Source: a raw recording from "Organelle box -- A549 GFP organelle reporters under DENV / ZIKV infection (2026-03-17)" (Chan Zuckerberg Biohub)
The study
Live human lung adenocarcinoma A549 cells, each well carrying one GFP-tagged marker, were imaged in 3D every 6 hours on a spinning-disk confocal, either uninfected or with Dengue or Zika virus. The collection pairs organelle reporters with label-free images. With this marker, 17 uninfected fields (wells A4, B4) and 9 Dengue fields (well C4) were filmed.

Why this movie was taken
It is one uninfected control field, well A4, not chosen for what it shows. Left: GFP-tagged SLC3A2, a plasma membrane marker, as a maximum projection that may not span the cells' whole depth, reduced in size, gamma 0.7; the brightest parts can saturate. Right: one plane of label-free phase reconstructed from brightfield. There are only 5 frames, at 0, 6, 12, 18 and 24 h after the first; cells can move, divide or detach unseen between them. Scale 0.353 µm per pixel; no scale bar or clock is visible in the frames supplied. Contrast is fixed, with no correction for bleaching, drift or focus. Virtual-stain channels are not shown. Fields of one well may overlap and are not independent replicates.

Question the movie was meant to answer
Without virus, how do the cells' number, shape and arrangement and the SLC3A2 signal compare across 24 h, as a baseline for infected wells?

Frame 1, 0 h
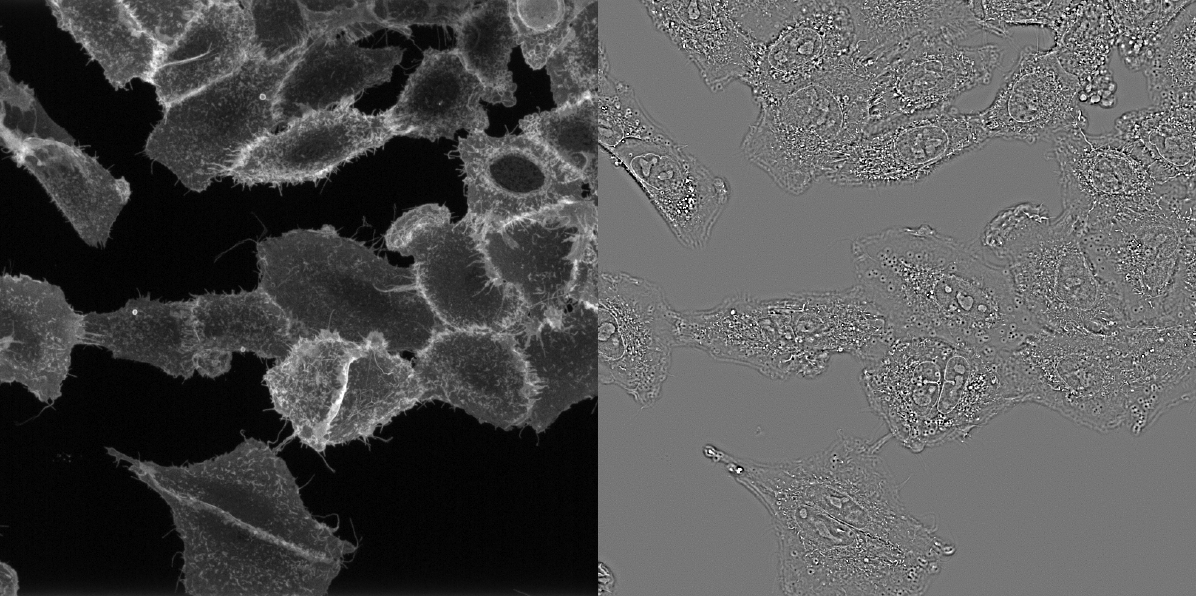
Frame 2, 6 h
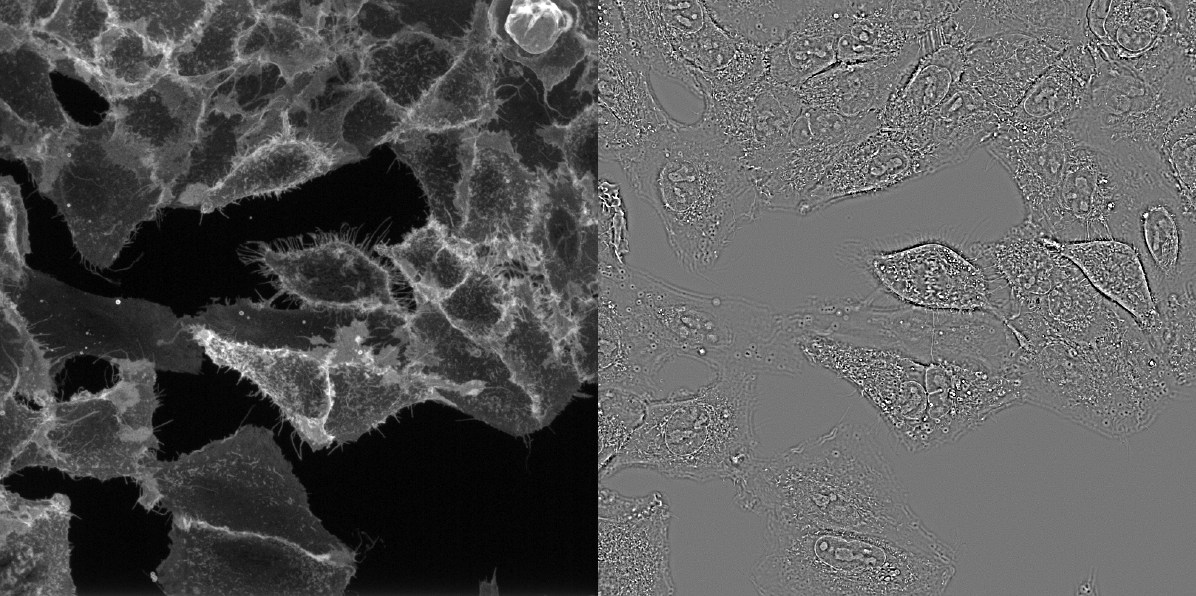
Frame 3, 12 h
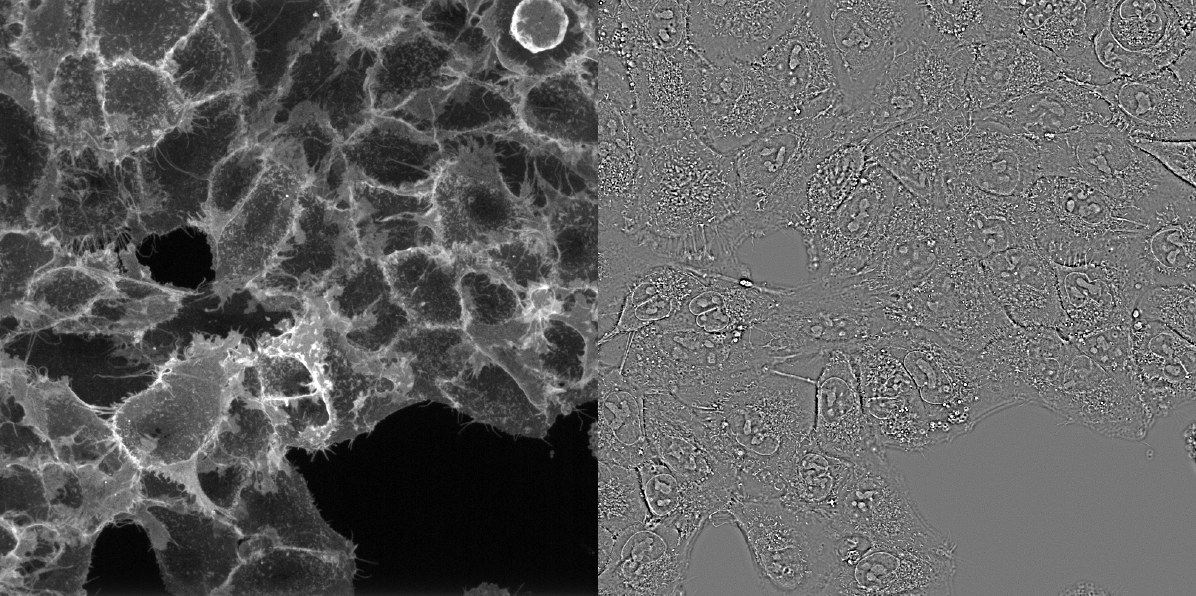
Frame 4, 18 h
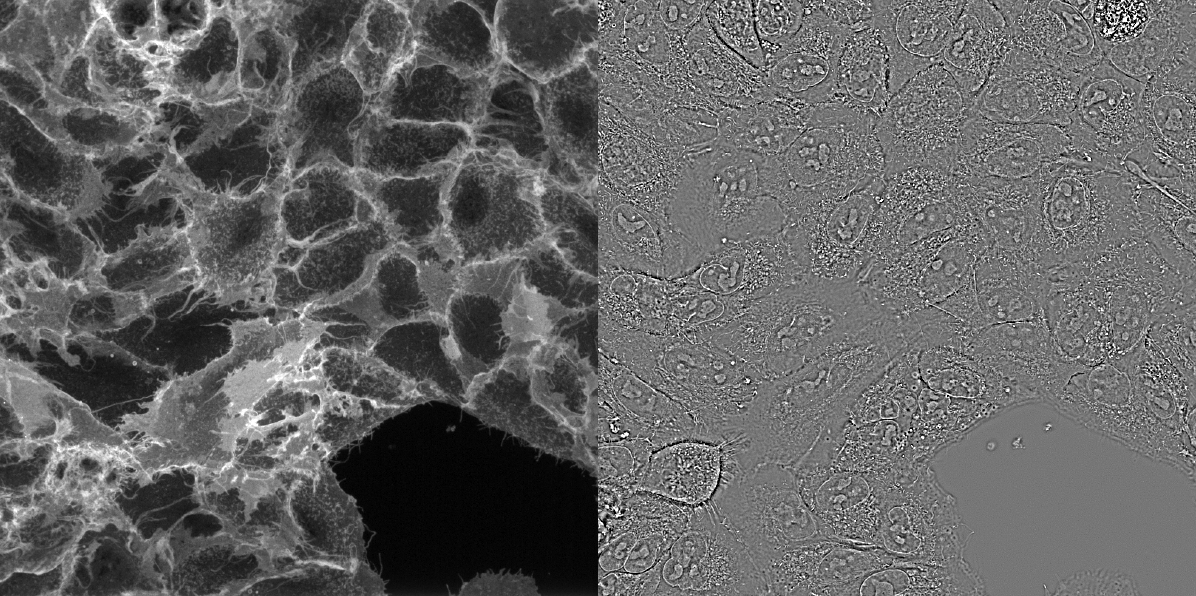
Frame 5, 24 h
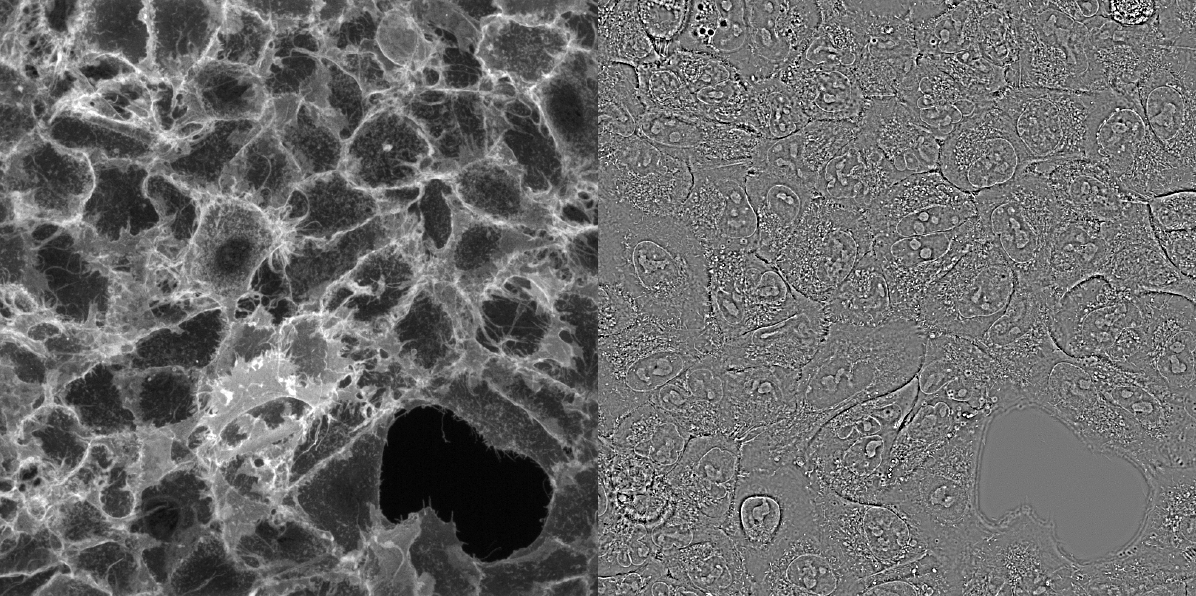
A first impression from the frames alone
A round body stays nearly fixed at the upper right and changes from a bright nucleated cell to a granular remnant that is not cleared by 24 h. Seen: a round SLC3A2 outline already lies here at 0 h. At 6 and 12 h a bright round cell with a nucleus sits in a ring formed by a neighbour. At 18 h a granular body without a visible nucleus or bright shell lies there, and a granular body is still at the top edge at almost the same place at 24 h. Inference: this could be a cell-in-cell structure whose inner cell dies and is degraded slowly, with the SLC3A2 coat lost before the body disappears. Staying put while the sheet rearranges could equally mean a body stuck to the substrate or lying on top of the sheet.

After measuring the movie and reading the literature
One cell, apparently engulfed, turns grainy and dim
In one place in an uninfected human lung cancer cell layer, a living round cell that seems to sit inside a neighbour is replaced within six hours by a similar-sized grainy body without the bright membrane signal, and a grainy body is still there six hours later.

The deciding test is missing: there is no z-stack to show a host membrane above and below the body. There are also no frames between 12 and 18 h and no death or pH dye. What follows is one event in one movie; none of five other movies shows the sequence.

The change itself is clear. At 6 and 12 h a round cell with nucleoli sits at the upper right in a bright SLC3A2 shell, 20.8 µm wide at 12 h. At 18 h a strongly granular body 20.1 µm wide, with no nucleus that can be made out, lies about 7 µm away. Rim GFP was 0.66 of full scale at 12 h; inside the 18 h body it reads 0.11-0.14, against a cell median of 0.20, and no shell is left. A granular body remains at 24 h, cut by the frame edge.

I put a cell inside a cell at about 65%. At 12 h a flattened contour with nucleolus-like texture presses against the round cell within a larger, dimmer outline, and a similar contour curves beside the body at 18 h. A crescent nucleus pushed to the edge marks host cells in entosis.

Several measurements go against this. At 0 h the phase plane shows no round cell under the smooth GFP dome. The 6 h crescent is featureless, so the bent nucleus is clear in only one of five frames. At 24 h the outlined cell below does not contain the body. GFP reads higher at 24 h (0.18-0.39) than at 18 h, probably from overlapping neighbours. Both Dengue movies contain granular bodies without a clear shell, and some also read dimmer than their surroundings, so neither graininess nor low GFP proves engulfment.

The projection matters. A maximum projection can make a cell on top look enclosed. It would not hide a bright shell within its depth, but it would miss one outside it. Phase is a single plane. Saturation at 6 and 12 h makes the shell values lower bounds. None of this would turn a nucleated phase cell granular while neighbours stay sharp, but a swap of bodies in the six-hour gap could.

The record has no paper and does not report this. The nearest paper opened, PMC5624876, describes entosis in adherent A431 and MCF7 with slow degradation of most inner cells. Falling vacuole pH at inner-cell death (PMC7822940) could dim GFP, but the cause here is untested. What is left as new is at most one probable A549 example seen with SLC3A2, a new case of a known kind. My searches covered titles and abstracts only. Tracing host membrane through the original z-stack would decide it.

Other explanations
1. Round cell lodged in a dent on top of a neighbour, dying there without engulfment: about 20%. For: absent from the phase plane at 0 h; a maximum projection cannot tell on from in; at 24 h the body is outside the cell below. Against: at 12 h it shares a phase plane with the flattened nucleus.
2. The live cell leaves and another dead body arrives between 12 and 18 h: about 11%. For: 6 h gap, 7 µm shift. Against: near-equal width and a nucleus still curved beside it at 18 h.
3. Arrested or multinucleate round cell that never entered another, then dies: about 3%. For: two or more nuclear contours. Against: the separate flattened contour at 12 h.
4. Imaging artefact: about 1%. Against: phase and GFP both change and neighbours stay sharp and bright.
Shell loss has its own open rivals: acid quenching, protein degradation, shedding, or membrane leaving the projected depth. None was tested.

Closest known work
PMC5624876 (opened, passages read): nearest. Entosis in adherent A431 and MCF7 at 1.5-2%; round inner cell, crescent host nucleus, stages of about 1, 7, 3, 3 and over 24 h; inner cell degraded in 9 of 13 traced MCF7 cases and exited in 4. Same: adherent culture, flattened nucleus, nucleated inner cell for hours, lasting remnant. Differs: not A549, no SLC3A2 reporter; enclosure was proven there by electron microscopy. Also, inner cells there shrink by stage, whereas here width was unchanged from 12 to 18 h.
PMC7822940 (opened, passages): vacuole pH falls as inner cells die (mean 4.90 for dead inner cells); uses keima in MCF7, MCF10A, SW480/E and MDA-MB-231/E.
PMC9632905 (opened, passages): engulfment and prey degradation by senescent MCF-7; no A549 hit.
PMC7563411, PMC8534218 (opened, passages): reviews; entotic figures in lung adenocarcinoma tissue.
PMC12218370 (opened, passages): cell-in-cell in A431, SK-BR-3 and H1299 lung cancer cells; no A549 hit; no enhanced inner-cell death seen.
PMC10787830 (abstract only): entosis and LAMP1 in liver cancer.
Left as new: at most one probable A549 example, seen with SLC3A2-GFP.

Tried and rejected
- Low-threshold phase contrast as a detector of granular bodies: marked ordinary cytoplasm everywhere. Above SD 70 it is more selective but still marks some living granular cells.
- First ring detector gave no output; the faster version worked.
- A dim smooth GFP disc at 24 h near (400,38), as the same body moved or a second case: phase shows a nucleus-like contour there and the granular body is still near its old place. Not counted.
- Ring hit at main 18 h (180,20): overlapping cells.
- Shell loss as unique to this body: rejected. Some granular bodies in DENV_4 at 24 h also read below their surroundings (0.21 against 0.24; 0.15 against 0.22), while others there and in DENV_6 read above (0.26 against 0.17; 0.36 against 0.25; 0.21 against 0.19).
- 24 h GFP rise as shell recovery: confounded by overlapping membranes.

